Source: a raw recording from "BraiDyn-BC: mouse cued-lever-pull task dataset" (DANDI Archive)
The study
25 water-restricted, head-fixed mice were trained over 15 sessions to pull a lever with the right forelimb within 1 s of a tone and hold it for water. The collection was made to relate cortex-wide activity to movement and to changes in behaviour during learning.

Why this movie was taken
It is one unselected excerpt of many, from training day 5 (29 of 36 trials rewarded), in an awake female VGluT1-Cre::Ai162 mouse, VG1-GC#54, 115 days old. GCaMP6s in excitatory neurons reports population calcium, imaged through the intact skull. Olfactory bulbs are at top, visual cortex at bottom, left hemisphere on the left. Left panel: blue-excited fluorescence. Right panel: blue minus violet dF/F against each pixel's 25th percentile in this clip, -4.9% (black) to +22.3% (white); some blood-flow signal may remain on vessels. Each frame averages 9 raw frames, about 0.3 s; 0 to 59.4 s; scale not recorded. Tones followed by successful pulls: 3.9, 23.4 s; water: 4.2, 23.6 s. Longer pulling bouts: 4.1-8.6, 11.5-14.2, 17.0-18.9, 23.5-28.2, 40.7-43.0 s, with shorter ones between and up to 56.9 s. Main licking: 4.2-5.5, 23.6-25.4 s. Single cells cannot be seen, and the clip may be uneventful.

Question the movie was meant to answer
Does activity across dorsal cortex change around tones, pulls, licks and water, or at other times, and if so where and when?

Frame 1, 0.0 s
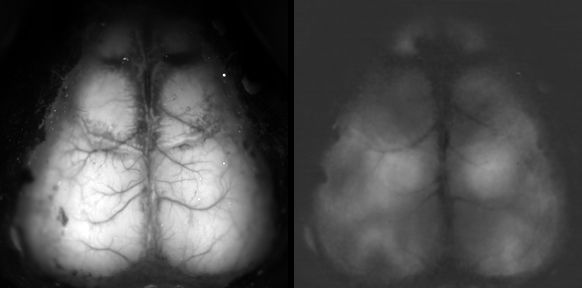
The dorsal cortex of this awake mouse is already active about 4 s before the first tone, and the activity is uneven. Its excitatory neurons carry GCaMP6s, which brightens when spiking and synaptic input raise calcium, so each spot pools many cell bodies, dendrites and axons. Frontal motor areas lie behind the olfactory bulbs, limb, trunk and face somatosensory areas lie further back and laterally, and visual cortex is at the rear, with retrosplenial cortex along the midline. Callosal axons and shared thalamic and neuromodulatory input normally keep the hemispheres broadly matched. A tone-cued right forelimb pull should engage auditory input, left motor and somatosensory cortex, and then licking and reward circuits; the experiment asks which of these change, and when.

Now calcium is highest in paired medial patches of central cortex, probably limb or trunk somatosensory territory, roughly 10% above each pixel's low reference. The right patch is compact, while left activity spreads further laterally. Posterior, probably visual, cortex is moderately raised on both sides, while frontal and retrosplenial cortex stay lower. No tone or long pull has come yet, so this may reflect posture, small body movements or spontaneous activity. The slow indicator may also still be reporting activity from before the clip.

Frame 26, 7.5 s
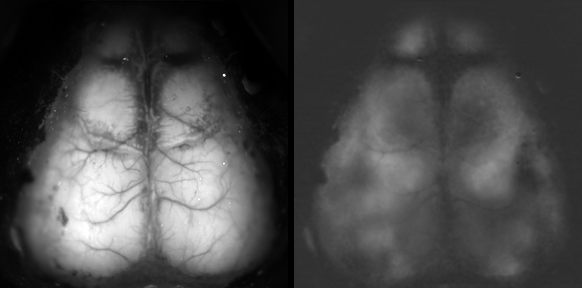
The cortex moves from brief spontaneous activity through a quiet state into movement. Frontal cortex flares to about 10% at 0.6 s and is silent by 1.2 s. The early somatosensory activity fades by 1.5 s, and from 2.1 s those patches sit below their low reference, perhaps because the mouse is holding still, though residual blood-flow signal could add to the dip. Paired anterolateral frontal areas then rise at 3.0 s and posterolateral, probably visual, cortex at 3.3 s, both to roughly 10%, while somatosensory cortex stays low. Both are already fading at 3.6 s, before the tone at 3.9 s, so the tone did not cause them; anticipation, movement preparation or a spontaneous state change could.

Visual cortex climbs again from 3.9 s, and frontal and somatosensory cortex join from 4.2 s, when tone, pulling, water and licking coincide. At 5.1 s a focus at the anterolateral edge of the left patch, probably forelimb cortex, is about twice as active as its right counterpart, as expected for a right forelimb pull. The medial patches peak near 6.0 s, after the main licking, about 17% on the left and 11% on the right, so continued limb or whole-body movement, highest in the clip around 4-6 s, probably drives them. They weaken by 7.5 s although pulling continues.

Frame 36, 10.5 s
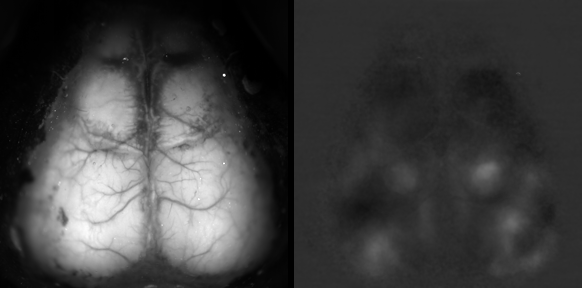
The cortex shifts from broad, movement-related activity to a quieter state with a few local active zones. Much of the widespread calcium signal has already dropped by 8.1 s, before the long pull ends at about 8.6 s, so pulling alone does not sustain it. A lateral frontal and somatosensory band, stronger on the left, holds until about 9.0 s and then fades by 9.9 s. Slow GCaMP6s decay may stretch that tail, and frontal cortex ends below its low reference.

The medial somatosensory patches shrink to compact spots. The left one weakens to about 1% while the right holds near 4% from 9.3 to 10.5 s, too steady for simple indicator decay. Modest continuing input is likely, perhaps from left-sided limb contact or posture. Posterior, probably visual, cortex is active in shifting patches: a left medial one lasts from 8.1 s, while right visual cortex dips below reference at 9.6-9.9 s and shows posterolateral spots by 10.5 s without a tone or lick, suggesting spontaneous activity. The olfactory bulbs, active together at 7.5-8.1 s, quiet by 9.6 s, perhaps as sniffing changes.

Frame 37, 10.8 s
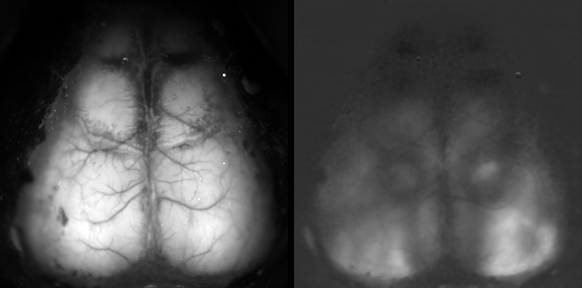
The excitatory population of posterior cortex switches on across both hemispheres within about 0.3 s. The scattered visual-area patches seen at 10.5 s become broad active territories, strongest on the right, where a less active pocket remains laterally. So sharp a rise fits calcium entry during near-synchronous firing and synaptic input better than slow blood flow, although vessel outlines show that some vascular signal remains.

The left lateral somatosensory area, just below its low reference, also rises, with weaker increases in retrosplenial and frontal motor cortex, while the olfactory bulbs dip. The right medial somatosensory patch persists but narrows, so it no longer dominates.

No tone, water or main licking accompanies this surge, and the next long pull begins only at 11.5 s. A spontaneous wave, or an arousal change shared through thalamic and neuromodulatory inputs, is plausible; visual input, a small unlisted movement or pull preparation could also contribute. The posterior bias makes purely motor preparation less likely.

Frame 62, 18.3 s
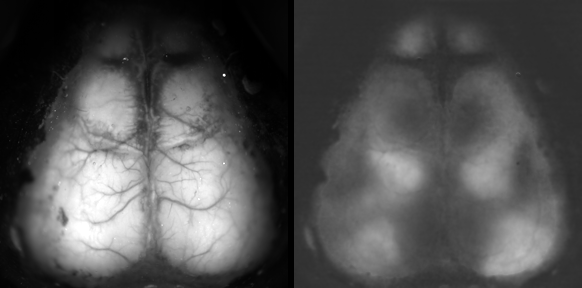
The cortex runs through a similar sequence around two uncued, unrewarded pulling bouts, so these patterns need neither tone nor water. Brief licking occurs early in both bouts (11.7-12.3 and 17.1-17.2 s), so they are not free of licking. Soon after the first bout starts, the posterior surge has collapsed, and frontal motor and medial somatosensory cortex are active (12.0 s). Frontal calcium then recedes slightly while both medial somatosensory patches climb to nearly 20% at 12.9-13.2 s, with the olfactory bulbs rising, perhaps through sniffing. The patches stay high at 14.4 s, then most of the cortex quiets by 15.9 s, posterior areas dipping below reference.

At the second onset, frontal and posterolateral, probably visual, cortex are strong at 17.1 s while the medial patches are weaker, near 6%; the patches peak at 18.0 s, and the bulbs follow. This order suggests a shared arousal or motor drive, then sensory feedback from movement. The near-equal medial patches point to whole-body or hindlimb movement, while a small left excess at their anterolateral edge, probably forelimb cortex, fits the right-forelimb pull. Posterior activity near both onsets leaves open that the 10.8 s surge was linked to the coming pull.

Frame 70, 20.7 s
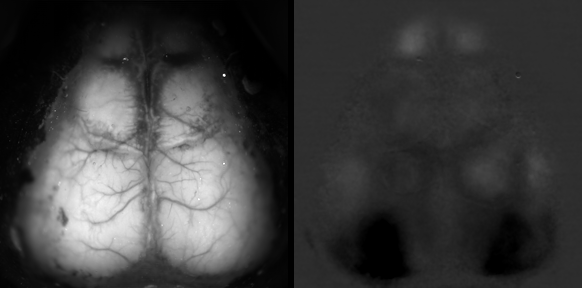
The cortex settles into a quiet state after the second uncued bout ends at about 18.9 s and body movement falls, and its areas shut down in sequence. Visual-area calcium drops by 18.6 s, recovers to about 10% posterolaterally in both hemispheres at 19.2 s, then collapses, with primary-visual territory below its low reference from 19.8 s.

The medial somatosensory patches outlast the pull, staying near 10% to 19.5 s. A band from the left patch toward posterolateral, possibly whisker-related, cortex fades with them; by 20.7 s only a weak right patch remains. Slow GCaMP6s decay explains part of this tail, but both patches brighten at 19.2 s, which suggests fresh input, perhaps from posture or a brief movement. Medial frontal and retrosplenial cortex flicker on at 20.1 s while visual cortex is silent.

The visual dip, reaching the display floor about 5% below reference at 20.7 s, is deeper than that at 15.9 s. In voltage imaging, arousal first depolarizes and then hyperpolarizes primary visual cortex [PMC5883328], so such a dip after an active bout may be inhibition or withdrawn drive, though delayed blood flow may deepen it. The olfactory bulbs dim but stay raised, perhaps through continued sniffing, outlasting the cortical activity.

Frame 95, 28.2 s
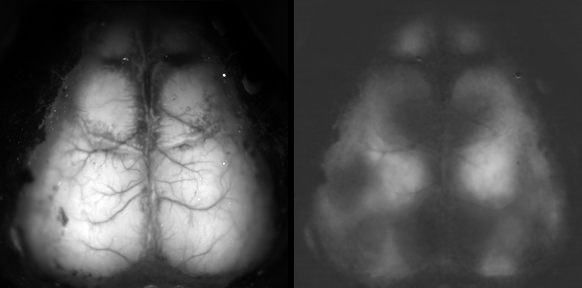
The cortex reverses its activity pattern around the second rewarded trial. By 21.9 s visual areas have recovered from their dip, while the medial somatosensory patches, lateral frontal cortex and olfactory bulbs have fallen. At 22.8 s, 0.6 s before the tone, posterior calcium jumps within about 0.3 s to 8-12% on the left and about 17% on the right while the somatosensory patches stay below reference. It is already falling at 23.1 s and nearly gone at 23.4 s, so the tone cannot have caused it, and it repeats the posterior rise before the first tone. The mouse is moving little then, so waiting quietly would fit, as would preparation or a spontaneous event; posterior activity need not mean movement.

Frontal cortex switches on at 23.7-24.0 s, and by 24.6 s, during pulling and licking, frontal and somatosensory neurons are active and posterior calcium has largely receded, least on the right. Tone, pull, water and licking come too close together to separate. The left patch leads through 25.8 s, fitting right forelimb use, but the right matches it by 27.0 s, after the main licking, suggesting continued bilateral body or limb input. Both decline by 28.2 s, the left more, as the pull ends.

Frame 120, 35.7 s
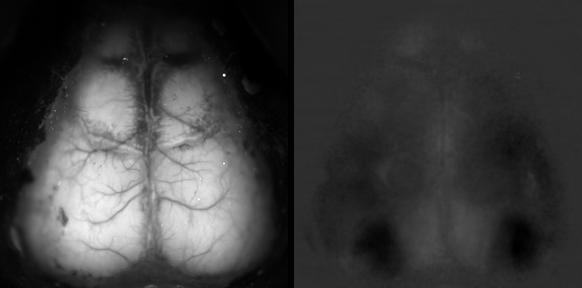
The cortex repeats its posterior-to-frontal-to-somatosensory sequence around an untoned, unrewarded pull, which ties the frontal and somatosensory part to movement. After the long bout, the medial somatosensory patches fade through 29.4 s and are nearly silent by 30.6 s, when visual areas rise, more on the right, well before any pull. At 31.8 s both frontal motor areas and lateral, probably face or whisker, somatosensory cortex switch on as a pull (32.0-32.9 s) with brief licking (32.1-32.5 s) begins. They peak at 32.1 s, frontal cortex near 15%, while the medial patches lag.

The medial patches peak at 33.0 s, with the bulbs rising just after, which fits limb feedback and sniffing. The left patch leads and holds to 34.5 s, through another brief listed pull at 34.0 s, consistent with right-forelimb use; a darkened vessel beside it shows some blood-flow signal remains.

Visual cortex flares on both sides at 34.8-35.1 s, peaking near 15%, after the movement, and then shuts down. By 35.7 s it falls close to 5% below reference, deeper than the surrounding cortex, while retrosplenial cortex stays slightly raised. This third post-activity visual dip suggests a recurring withdrawal of drive or active inhibition, possibly deepened by delayed blood flow.

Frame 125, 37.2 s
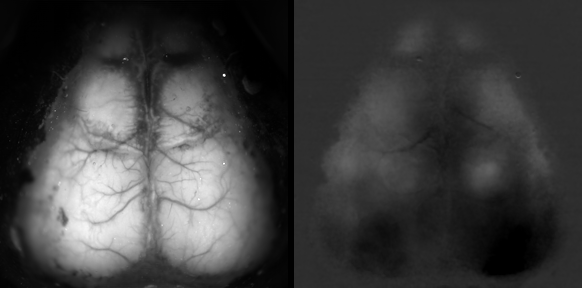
The cortex breaks its quiet with a brief, nearly bilateral burst as the mouse makes a short pull (36.1-36.5 s) with brief licking (36.2-36.5 s), and this time no strong posterior surge immediately precedes it. Right visual cortex recovers from its dip by 36.0 s and rises only slightly, while the left stays low. By 36.3 s excitatory neurons in lateral frontal and medial somatosensory cortex are active together, so a posterior lead is not obligatory.

Activity peaks around 36.6 s at roughly 5-7%, then narrows. The medial patches become more compact by 36.9 s, and the right one slightly outlasts the left at 37.2 s as the bulbs brighten. Pulling and licking with body movement and sniffing would fit, with lingering left-sided limb or trunk input. Vessels near the midline go from bright to dark, so blood flow contributes there.

Right visual cortex falls to the display floor between 36.9 and 37.2 s, the left less, while frontal and somatosensory cortex are still weakly active. Visual dips therefore need not await general quiet; their asymmetry argues against a purely global arousal drop and favours local inhibition or lost input.

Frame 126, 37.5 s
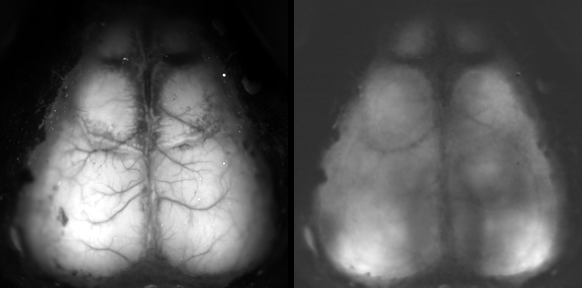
Excitatory neurons in visual cortex switch from a deep dip to the strongest activity in the cortex within about 0.3 s, as a pulling bout listed from 37.5 s begins. Both posterolateral territories climb to nearly 20% above reference, by a similar amount on each side. A jump this fast fits near-synchronous firing and synaptic input, possibly a rebound after inhibition, better than blood flow.

Frontal and lateral somatosensory areas rise too, to about 8-9%, retrosplenial cortex less, while the bulbs barely change. The steady bulbs and the absence of tissue displacement argue against a light or motion artefact; the faint brightening of tissue edges is probably scattered fluorescence. The right medial somatosensory patch persists, now outshone.

This resembles the 10.8 s surge, again without tone, water or licking, but here a pull starts with it, so movement onset and its arousal are the simplest explanation. A shared thalamic or neuromodulatory drive or visual input could recruit both hemispheres. My inference of local inhibition or lost input at 37.2 s must therefore allow rapid, bilateral release.

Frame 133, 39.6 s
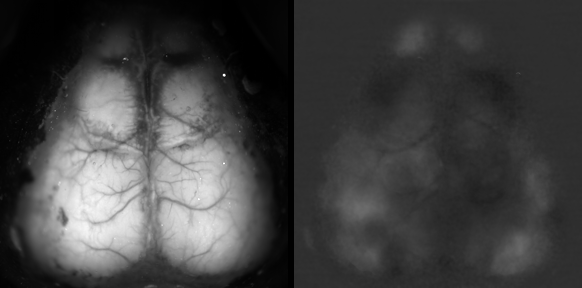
The visual-cortex surge continues to build and hands over to somatosensory cortex during a pull (37.5-38.8 s) before most of the cortex shuts down. Posterior calcium peaks at about 38.1 s, beyond the top of the display range on the left and at the right posterolateral rim, and the left overtakes the right. Growth over several frames and an orderly shift between areas make a brief light or motion change a poor explanation for the surge.

Lateral frontal neurons quiet between 37.8 and 38.4 s as the medial somatosensory patches strengthen to about 19% on the left and 14% on the right. The right-forelimb pull and accompanying body movement probably supply that input. The left posterior territory then breaks up around a less active pocket, probably within visual cortex, suggesting that neighbouring areas lose drive at different rates.

Between 39.0 and 39.6 s, just after the pull ends, nearly everything collapses, leaving posterolateral remnants, while lateral frontal cortex dips below reference. That drop is fast for GCaMP6s, so residual blood-flow signal, which builds during this bout, may steepen it. The bulbs stay active, outlasting the cortical activity.

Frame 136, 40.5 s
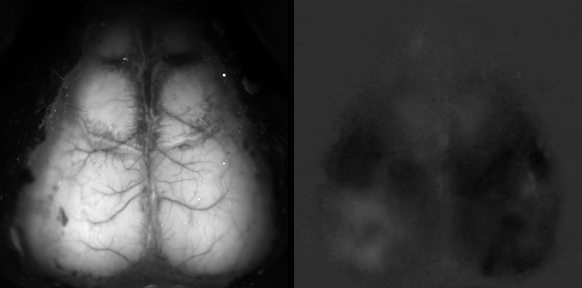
The cortex enters one of its quietest states just before the 40.7 s pull, and the two visual cortices part ways. The last posterior activity collapses by 39.9 s, with part of left visual cortex falling below its low reference. Left posterolateral neurons then recover by 40.2 s and hold a modest rise around the same less active pocket, while right visual cortex sinks further. Such asymmetry points to local or lateralised drive, perhaps from the right visual field, rather than arousal alone.

Somatosensory cortex on both sides drops close to 5% below reference from 40.2 s, consistent with little limb or whisker input while the mouse holds still, though delayed blood flow after the large surge could deepen it. Medial frontal cortex stays near or slightly above reference, too weak to call preparation. The olfactory bulbs now fade too, perhaps as sniffing slows. A strong bilateral posterior rise is therefore not required immediately before a pull.

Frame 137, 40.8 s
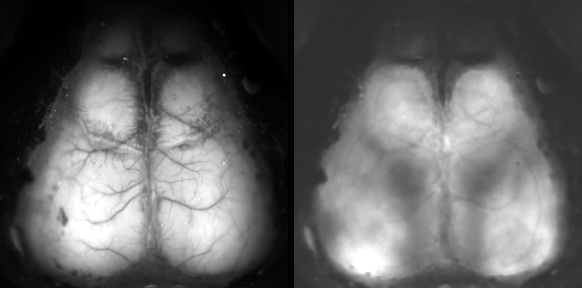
Excitatory neurons across nearly the whole dorsal cortex switch on together as the long pull begins at 40.7 s, ending the quiet state within about 0.3 s. Frontal motor and visual areas climb to roughly 14-20% above reference in both hemispheres, with the left posterolateral edge exceeding the display range, while right visual cortex reverses its dip. Such breadth suggests a shared thalamic or neuromodulatory drive around movement onset, alongside motor commands. The olfactory bulbs barely change and the tissue does not shift, so light or motion artefact is an unlikely cause; the faintly brighter tissue edges are probably scattered fluorescence.

The medial somatosensory patches rise least, remaining paired low islands about 5-8% above reference, and retrosplenial cortex is intermediate. Limb or trunk feedback has probably not yet built up, although local inhibition is possible. The left patch does not lead, so this onset is not dominated by right-forelimb input.

With 0.3 s sampling, the posterior and frontal rises cannot be ordered against each other or placed clearly before the pull.

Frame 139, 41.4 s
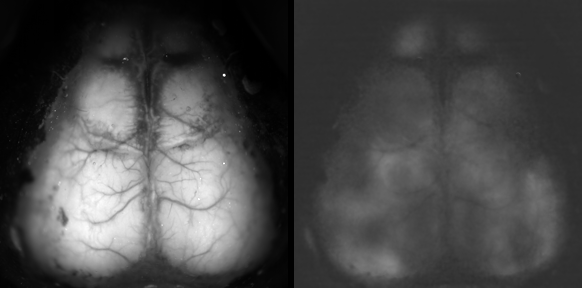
The cortex-wide surge collapses within about 0.6 s although the pull continues to 43.0 s, so it marks a transient around movement onset rather than sustained pulling. Frontal motor cortex falls most, from roughly 14-18% to about 3%, and visual cortex retreats to a left posterior remnant and a right lateral band around a less active pocket.

The medial somatosensory patches barely change in absolute terms. They stop being low islands mainly because their surroundings fall, and the left one now has a modestly active rim. Weak limb or trunk input is probably holding them up, but this is not yet the strong somatosensory phase of earlier bouts.

The olfactory bulbs begin a small rise as cortex falls, more on the left, perhaps with renewed sniffing.

This decline is fast for GCaMP6s, but it is present in the calcium fluorescence before blood-flow correction, and the tissue does not move. A very brief, synchronous burst followed by reduced firing is therefore more likely than a light or motion artefact, although blood flow may still steepen the fall.

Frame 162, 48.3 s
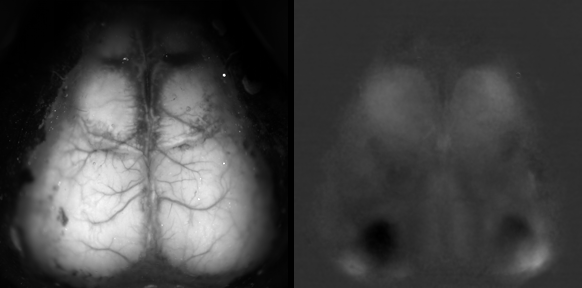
The cortex completes its delayed somatosensory phase, then withdraws activity area by area. By 42.6 s, still within the pull and after brief licking at 42.1-42.3 s, both medial patches and lateral, probably face or whisker, cortex are moderately active. The patches peak at 43.2 s, 11% on the left and 7% on the right, as the pull ends, consistent with limb and body feedback building after onset; darkened vessels show blood flow contributes. They shrink to compact remnants at 43.8 s, while frontal cortex and parts of visual cortex dip below reference.

Anterolateral frontal areas rise to 6-9% at 44.7 s around a brief pull at 44.5 s, without the somatosensory patches. Small posterolateral visual territories remain on both sides at 45.0 s. By 45.6 s lateral somatosensory cortex falls to the display floor, more extensively on the left, perhaps through lost input or inhibition during stillness, deepened by delayed blood flow. Paired anterolateral frontal areas return at 46.8-47.1 s with no listed pull or lick, as lateral cortex recovers, and both quiet again by 48.0 s.

At 48.3 s frontal activity is broader, while a round zone in left visual cortex, and a weaker one on the right, goes silent beside active neighbours. Such sharp boundaries favour local inhibition or lost visual input over a general arousal drop.

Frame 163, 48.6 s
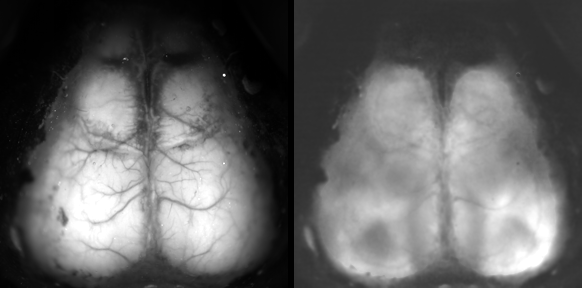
The excitatory population switches on across almost the whole dorsal cortex within about 0.3 s as a brief pull is recorded at 48.5 s, the second truly cortex-wide surge after 40.8 s. Both frontal motor areas reach roughly 13-14% above reference, and visual cortex rises most, with its right lateral rim exceeding the display range. A small focus in front of right visual cortex, probably a higher visual or parietal area, also stands out.

The two silent visual zones jump to about 9% on the left and 16% on the right, yet remain troughs among brighter neighbours. A shared thalamic or neuromodulatory drive therefore seems to add to the local pattern without erasing it, and whatever silenced those zones did not block their recruitment. Lateral somatosensory cortex rises least, to 6-8%, and the medial patches, near 11-12%, do not stand out from their surroundings, so limb feedback is not leading.

The olfactory bulbs do not change, which argues against a uniform light increase, and the tissue does not shift. No tone, water or licking coincides, so movement onset with a change in arousal is the likeliest trigger.

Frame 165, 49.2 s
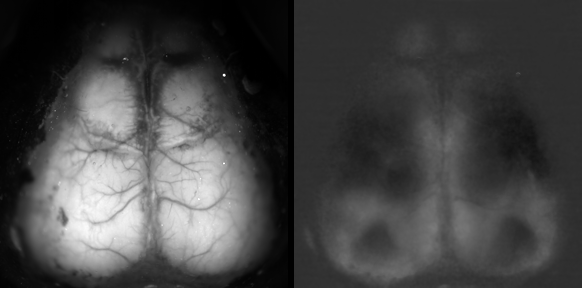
The excitatory population loses its cortex-wide surge within about 0.6 s, exposing the local pattern beneath it. Most of the fall comes by 48.9 s, when both round visual zones sit again as troughs among more active neighbours. These zones end near their low reference, so whatever keeps them quiet, perhaps inhibition or missing visual input, probably outlasted the surge.

By 49.2 s lateral somatosensory and adjoining frontal cortex drop below reference, deepest on the right, and the left medial somatosensory patch is low too, consistent with little limb or whisker input. Retrosplenial and neighbouring midline cortex stay raised by 5-7%, as does the visual territory around the zones. The olfactory bulbs rise very slightly, more on the left, as after the 40.8 s surge, perhaps with sniffing.

A drop this steep is fast for GCaMP6s, but the uncorrected calcium fluorescence falls just as steeply and the tissue does not move, so a very brief synchronous discharge is more likely than an artefact. Large, brief, cortex-wide calcium flashes have been traced to epileptiform discharges in some GCaMP6 mouse lines [PMC5604087]; this mouse's line was not among those listed there, and the timing at a pull favours ordinary movement-related drive, but only electrical recording could exclude it.

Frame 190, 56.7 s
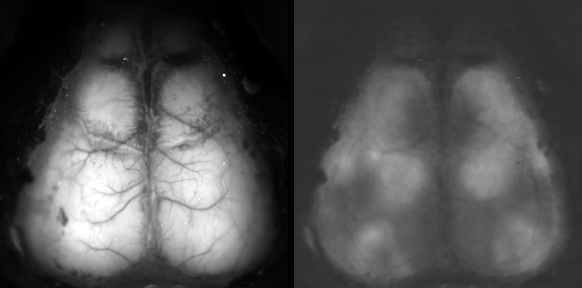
The cortex cycles repeatedly between frontal and somatosensory activity, mostly around short pulls, with deep sensory quiet between them. At 50.4 s, after a pull at 49.9 s, the right medial somatosensory patch leads, so a right-forelimb pull does not always give a left lead; left-sided limb or body input may dominate. Frontal motor and lateral somatosensory cortex switch on at 51.3 s with the next pull (51.2-51.9 s), the right patch again leading. By 52.8 s only compact medial patches remain, while right visual cortex drops near the display floor and stays there past 53.1 s.

Frontal areas return at 54.0 s, to about 10%, with a brief pull at 53.9 s and without those patches. Visual cortex then surges on both sides at 54.6 s, more on the left. At 55.5 s lateral somatosensory cortex and both round visual zones reach the floor together, while retrosplenial and midline cortex stay raised. My 48.3 s emphasis on purely local visual silencing was therefore too narrow: a resting state that withdraws drive from several sensory areas is plausible, with delayed blood flow deepening it.

From 56.1 s, in a pulling bout listed from 55.8 s with licking at 56.0-56.4 s, frontal, visual and medial somatosensory neurons rise together, and by 56.7 s all are strong on both sides, including those zones, suggesting limb feedback is already arriving. The bulbs stay quiet.

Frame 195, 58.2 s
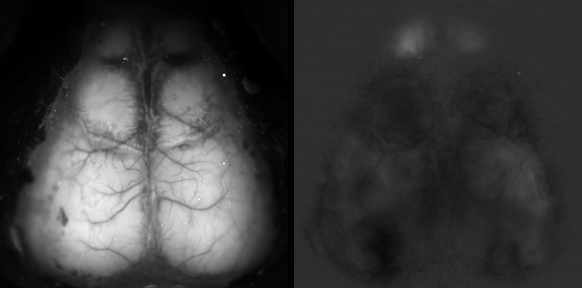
The cortex finishes its movement-related burst by passing activity from front to back, then falls silent. Both medial somatosensory patches peak at 57.0 s, as the last short pull ends at 56.9 s. The left is slightly stronger and brightest at its anterolateral edge, which fits right-forelimb feedback on top of bilateral body input. Frontal calcium recedes first, the patches fade next, and posterolateral visual cortex peaks last at 57.6 s, more on the right. This reverses the posterior-first order I described earlier, so visual activity can also follow movement, perhaps through release from inhibition or a new spontaneous event.

Nearly everything collapses by 57.9 s. By 58.2 s frontal and midline cortex are below reference and the left round visual zone is near the floor, the right less so, while right lateral somatosensory cortex stays slightly raised. Withdrawn drive or inhibition is plausible, with blood flow probably steepening the fall.

The olfactory bulbs, quiet at 56.7 s, switch on from 57.0 s and stay active, more on the left, probably with sniffing.

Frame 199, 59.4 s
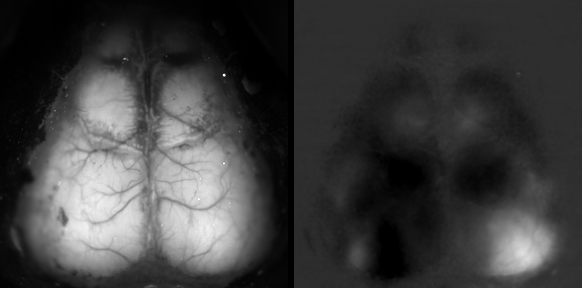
The cortex sinks into deep sensory quiet, then releases mainly one visual cortex. A small right posterolateral visual focus appears at 58.5 s but fades, and the olfactory bulbs go quiet by 58.8 s, perhaps as sniffing slows. By 59.1 s the medial somatosensory patches and both visual areas lie far below reference, deepest on the left, consistent with stillness and withdrawn drive or inhibition, with delayed blood flow probably adding.

Within the next 0.3 s, right visual cortex climbs from that dip to more than 15% above reference, while the left shows only a small posterolateral focus beside a zone still at the floor. Medial frontal areas recover slightly on both sides to about their reference, but the somatosensory patches stay silent. Left-visual-field input or a spontaneous rebound could explain this, with no tone, pull or lick listed since 56.9 s. So confined a jump cannot be a shared light or motion change, and it shows that one visual cortex can be recruited without the other. The clip ends before its outcome is known.

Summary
Excitatory neurons across dorsal cortex take thalamic, callosal and neuromodulatory input, and GCaMP6s reports their pooled calcium. This mouse's cortex alternated between quiet and active states within seconds, largely in step with movement. Averaged over the 15 listed pull onsets, including brief ones, frontal, lateral somatosensory and visual cortex rose together within about 0.3 s. The paired medial somatosensory patches stayed high longer and usually peaked later (6.0, 13.2, 33.0, 38.4, 43.2 s), as expected if limb and body feedback builds. In some bouts visual cortex rose first (3.3, 10.8, 22.8 s); in others it flared during or after the movement (34.8, 54.6, 57.6 s). Broad surges at 37.5, 40.8 and 48.6 s coincided with pull onsets; the posterior surges at 10.8 and 22.8 s did not. The 40.8 and 48.6 s surges collapsed within about 0.6 s, but they are present in the uncorrected calcium signal without tissue movement, so they are probably real. Visual cortex dipped repeatedly (20.7, 35.7, 37.2, 48.3, 55.5 s), through withdrawn drive or inhibition. At 59.4 s right visual cortex rose alone.

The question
Partly answered. Activity clearly changes around pulls, rewarded (4.5-6.0, 24.0-27.0 s) or not (12.0-13.2, 32.1-33.0, 40.8-43.2 s), so neither tone nor water is required; brief licks accompany several unrewarded bouts. The left patch and its anterolateral, probably forelimb, edge lead in both rewarded bouts, fitting right-forelimb use, but the right catches up and leads around the 49.9 and 51.2 s pulls. Posterior cortex rises before both tones (3.3, 22.8 s), so the tones cannot cause that. Tone, pull, water and licking overlap too closely, over only two rewarded trials, to separate. Large changes also occur without a listed event at that moment (10.8, 22.8, 59.4 s). The same mouse at rest shows similar cortex-wide surges with no lever pull, so pulling is not necessary for them.

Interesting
1. Round visual zones go silent beside active neighbours (48.3 s), and wedge-like ones fall at 20.7 s. Primary visual cortex may lose drive separately from higher visual areas; in voltage imaging, arousal depolarizes then hyperpolarizes it [PMC5883328]. The pattern is fairly certain; its cause is not, since delayed blood flow could deepen it and the percentile reference places some frames below zero by construction. Retinotopic mapping, eye video and local interneuron recordings would test this.

2. Right visual cortex jumps alone from a deep dip (59.1-59.4 s), and the cortex-wide flashes last well under a second. The first could be left-field input, an eye movement or local rebound. The flashes could be arousal or movement drive, or epileptiform events like those in some other GCaMP6 lines [PMC5604087]. The events are clear; their mechanism is a guess. Pupil and eye tracking with cortical field recordings would help.

3. The olfactory bulbs follow the medial somatosensory patches by about 0.3-0.6 s, so they stay active as cortex quiets (20.7, 39.6 s) and are quiet at frontal onset (48.3 s). Sniff-driven input is plausible, since sniff bursts raise bulb output-neuron calcium even in clean air [PMC3610170], with moderate confidence. Simultaneous nasal-airflow recording, compared with the violet channel, would separate sniffing from blood flow.

